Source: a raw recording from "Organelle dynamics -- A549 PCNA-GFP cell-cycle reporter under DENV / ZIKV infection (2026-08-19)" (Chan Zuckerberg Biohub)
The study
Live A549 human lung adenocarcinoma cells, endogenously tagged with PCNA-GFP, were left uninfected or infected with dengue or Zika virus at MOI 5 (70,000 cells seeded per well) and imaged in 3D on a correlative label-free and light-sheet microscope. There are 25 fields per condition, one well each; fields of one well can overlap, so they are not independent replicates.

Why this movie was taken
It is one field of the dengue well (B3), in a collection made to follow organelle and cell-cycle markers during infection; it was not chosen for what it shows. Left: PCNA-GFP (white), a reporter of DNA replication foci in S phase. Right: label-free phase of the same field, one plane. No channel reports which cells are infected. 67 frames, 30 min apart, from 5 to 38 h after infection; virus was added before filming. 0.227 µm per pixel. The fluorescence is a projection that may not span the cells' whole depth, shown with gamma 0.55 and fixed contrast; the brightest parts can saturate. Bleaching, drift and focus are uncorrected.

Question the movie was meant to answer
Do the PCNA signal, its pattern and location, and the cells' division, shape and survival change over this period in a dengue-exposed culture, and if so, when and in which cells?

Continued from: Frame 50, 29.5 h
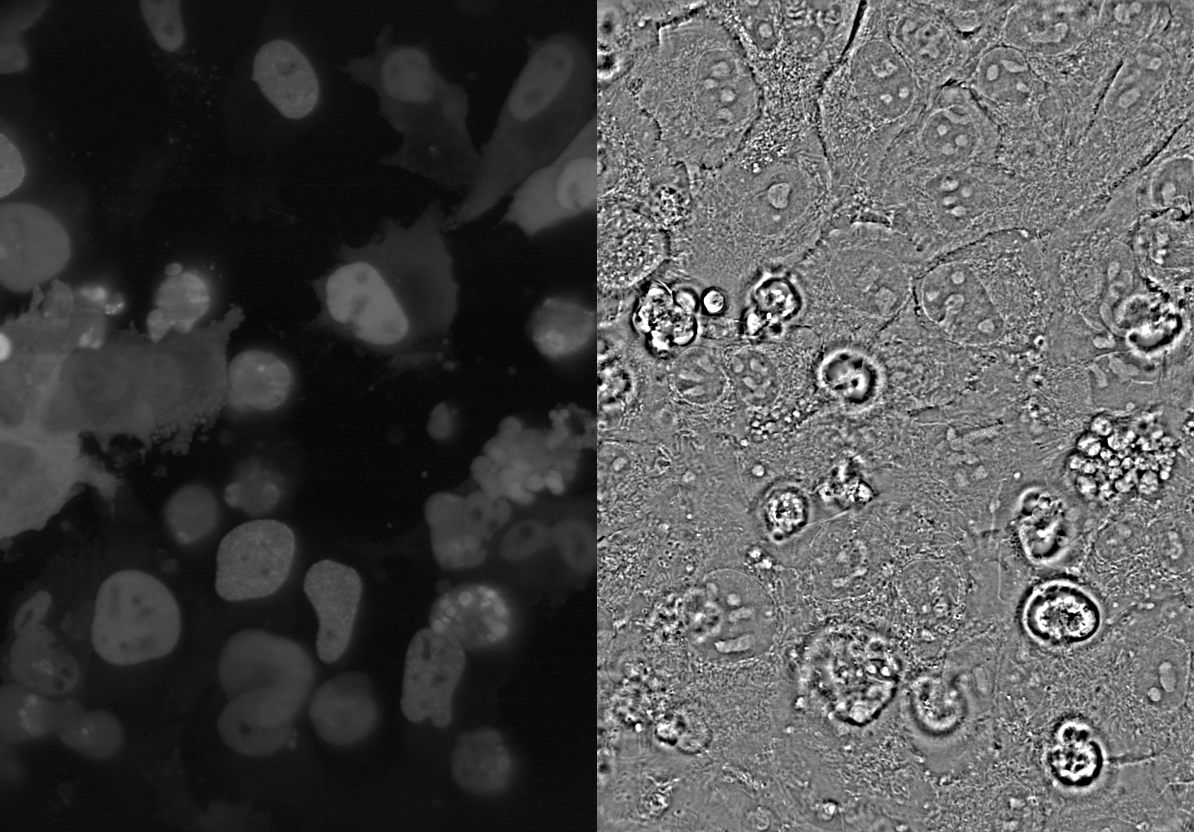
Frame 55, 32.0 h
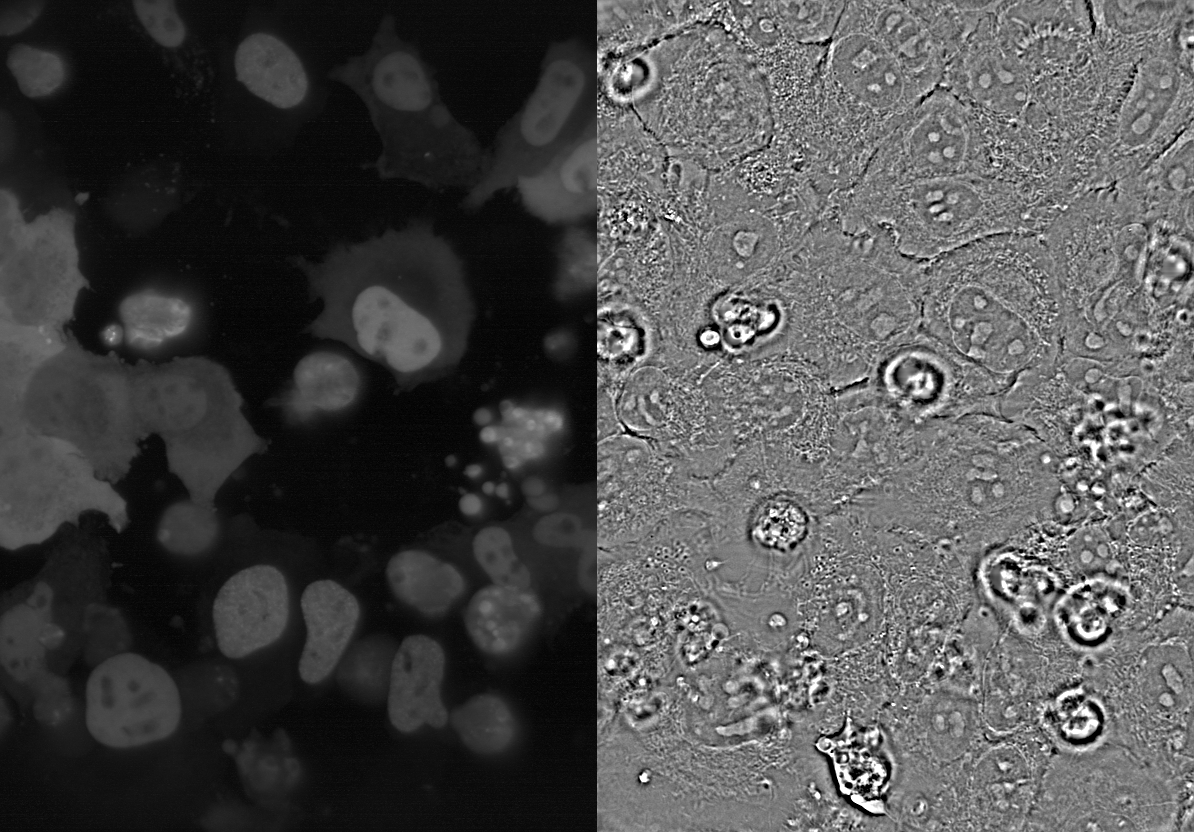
Mitotic exit continues at the left, while new death is mainly in a cell almost without PCNA signal. The left-cluster cell that rounded at 29.5 h is irregular at 30.0 h and flat by 30.5 h, with PCNA throughout its cytoplasm. That fits mitotic exit better than death, although I cannot count its daughters. Beside it, the left-of-centre daughters outline their nuclei a little more clearly, but about five hours after division much PCNA remains cytoplasmic, again suggesting slow nuclear recovery.

Near the lower centre, a barely labelled cell retracts at 30.0 h, blebs by 30.5 h and is a shrunken remnant by 32.0 h, so PCNA alone undercounts deaths. The swollen dead body just above it distorts at 30.0 h and loses nearly all signal by 31.0 h, probably by rupture and leakage, though detachment is possible. At the right, the blebbing corpse sheds smaller bodies.

The lower-centre pair stays nearly smooth, without foci or rounding, ten hours after their foci faded. They have either completed S without a visible late stage and remain in G2, or stopped replicating partway.

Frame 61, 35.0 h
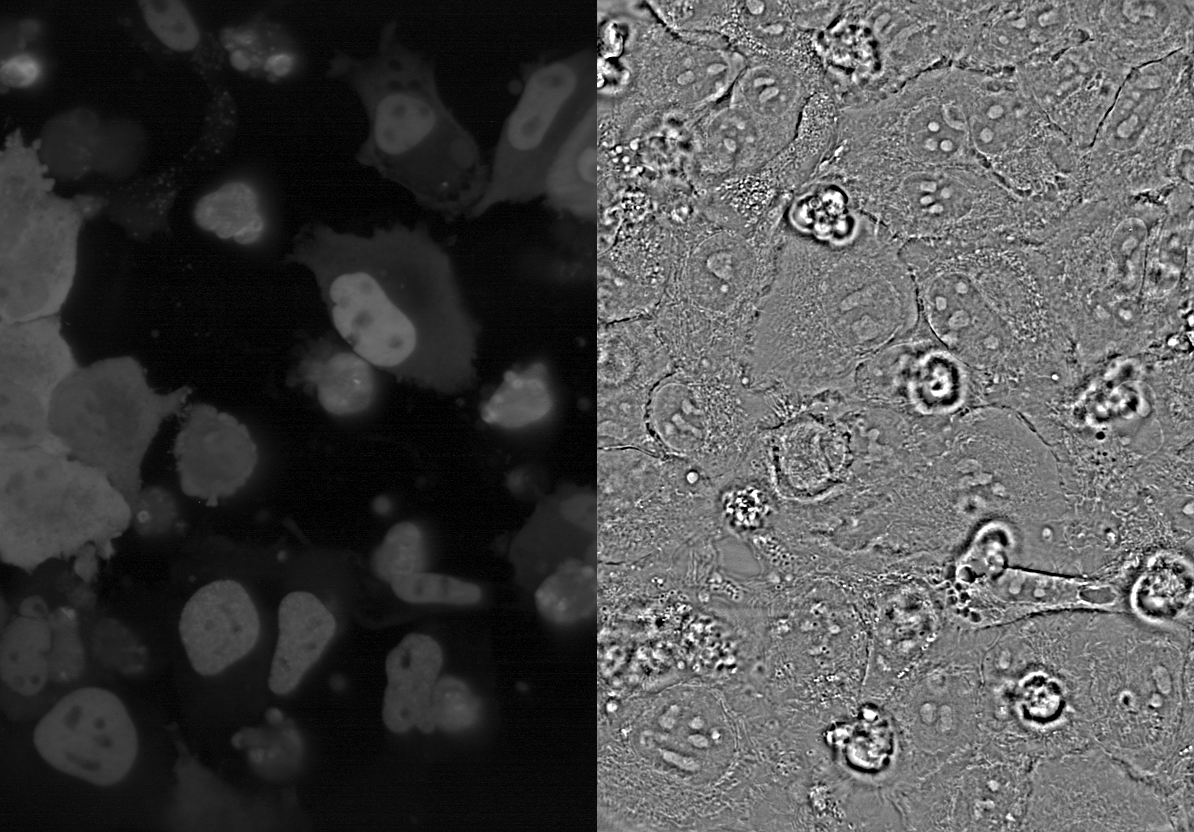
Division is still possible here, at least in cells that carry almost no PCNA signal. Near the upper left, one such cell loses its nucleoli at 32.0 h, rounds on retraction fibres with a clear metaphase plate at 32.5 h, is two cells by 33.0 h and has nucleolated daughters by 33.5–34.0 h, which stay intact to 35.0 h.

Death again comes with little warning. The upper-edge nucleus that had regained foci at 25.5 h has been smooth since about 29 h and is intact at 33.0 h; it condenses into a compact bright mass by 33.5 h and breaks up among blebs by 34.0 h. It therefore died outside visible replication, in an apoptosis-like collapse, with the trigger unknown.

One left-of-centre daughter never fully restores nuclear PCNA. It stays spread until 34.5 h, then retracts by 35.0 h with its nuclear outline hard to see; whether this is early death or a passing contraction is not yet clear. The swollen corpse below it abruptly loses most PCNA by 35.0 h, while phase still shows a shrunken granular body, so membrane rupture and leakage fit better than detachment. The right-hand corpse is compact again by 33.0 h.

The lower-centre pair stays nearly smooth, with no foci and no mitosis.

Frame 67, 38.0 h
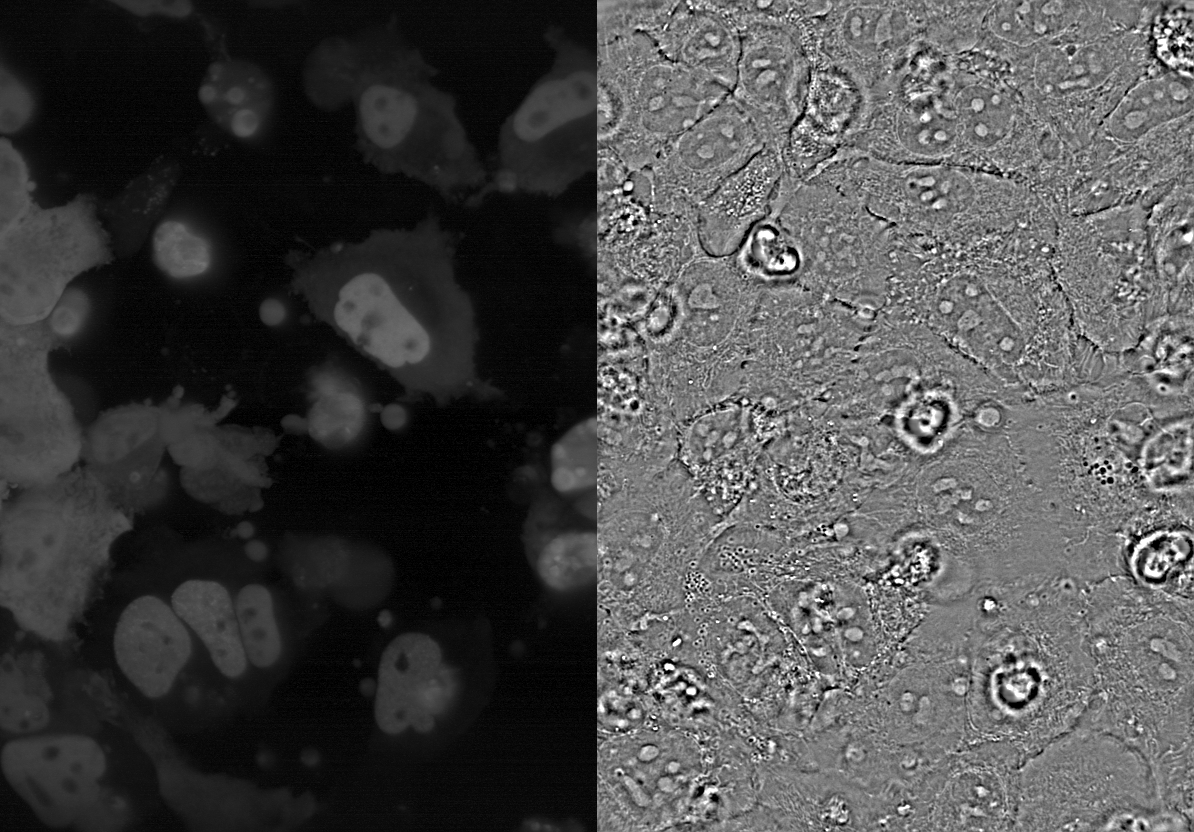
An old corpse finally loses its membrane. Near the lower centre, a rounded, refractile body, dead-looking since about 29 h and probably the cell that collapsed at 26.0 h, lies against an elongated, intact nucleus. At 37.0 h it is compact and bright; by 37.5 h it has swollen and lost most of its PCNA, while phase shows a pale blister beside granular debris, fitting rupture and leakage as in secondary necrosis some eleven hours after collapse. The elongated nucleus, probably a daughter of the right-edge division, survives and settles beside the lower-centre pair.

The left-of-centre daughter recovers its nuclear outline by 35.5 h, sheds fragments, contracts again and is spread but ragged at 38.0 h. A barely labelled cell also narrows at 37.0 h without leaving an obvious corpse, so contraction is not always terminal.

Survivors look stalled rather than cycling. The bright central nucleus finished S at 20.5 h through a normal coarse stage, yet 17 h later it is still smooth and undivided; its outline has grown by about half, and PCNA around it has risen from about 6 to 18% of the nuclear level without a mitosis. This suggests a long G2 arrest. The lower-centre pair stays nearly smooth, about 16 h after their foci faded. I see no division or new S-phase entry; infection as the cause remains unproven.

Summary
These A549 cells load PCNA clamps onto replicating DNA, then release them as the last forks finish. In full form, nuclei pass from fine foci to coarse clusters to a smooth signal with dark nucleoli. Early on the cycle ran normally: at 5.0 h many nuclei held foci, a late-S pair became smooth by about 7 h and divided by 9.0 h, and even two giant nuclei finished S by 11.5–13 h and divided by 14.5 h. In these cells G2 lasted only 1–2 h. Later it was often longer: about 3 h before the division at 20.0 h, and 4.5 h before that at 27.0 h.

Clear deaths began at 16.0–16.5 h and continued throughout, alongside division. Cells blebbed and condensed within about an hour, as in apoptosis; some corpses swelled and lost PCNA hours later, probably by rupture. Deaths struck S-phase, smooth and recently replicated nuclei alike. Several nuclei lost fine foci without a coarse stage, and two regained them after 1.5–2 h. The last clear new S entry was at 20.0 h. PCNA-labelled cells last divided clearly at 27.0–27.5 h, with a probable mitotic exit by 30.5 h, but a cell almost without PCNA signal divided at 33.0 h. By 38.0 h survivors were nearly all smooth.

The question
Partly answered. PCNA pattern, division and survival all change in this field. Nuclei with foci fall from about half at 5–20 h to a fifth at 23 h and one of 16 at 38 h. Two other fields of the dengue well also lose them, but so does one of three uninfected fields, so this decline alone is not specific. Death is more distinctive: the area of refractile, blebbing or rounded cells rises from below 1% to 3–6% after about 17 h here, and to similar levels in the other two dengue fields by the mid-20s or later. It stays mostly below 2% in the three uninfected fields, apart from one brief peak. Diffuse cytoplasmic PCNA changes in individual cells, but its area across the field is no greater than in uninfected fields.

The movie cannot say which cells were infected. Each condition is one well, so a well effect, crowding or light stress cannot be excluded, and fluorescence dims with time. An infection marker and replicate wells are needed.

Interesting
1. Nuclear PCNA recovered ever more slowly after division: within about 2 h in the first daughters, 4–6 h in some later ones, and incompletely after 5–10 h from 20 h on. The bright central nucleus also gained cytoplasmic PCNA without dividing. Slow import or a leaky envelope could explain both; in Huh-7 cells dengue's protease damages nucleoporins (PMC7354628). Confidence: moderate for the delay, low for the cause. Test: time recovery in uninfected cells, with an import reporter and NS3 staining.

2. S phase often failed to run its full course. One pair kept fine foci for about 14 h and died; the lower-centre sisters lost theirs at 22–22.5 h without coarsening and did not divide in the next 15 h. In HeLa cells S takes about 7 h, and mild replication stress prolongs fine foci (PMC3447815). The central nucleus did finish S, then stayed undivided for 17 h. Replication stress and G2 arrest fit. Confidence: moderate for the patterns, low for the cause. Test: EdU pulses, γH2AX, DNA content and mock wells.

3. Deaths often struck adjacent cells in different cycle stages (16–25 h), while other neighbours survived. This could reflect local viral spread, damage from dying cells, or chance in a crowded field. Confidence: low without spatial statistics. Test: map deaths against viral antigen and a caspase reporter, with caspase inhibition.

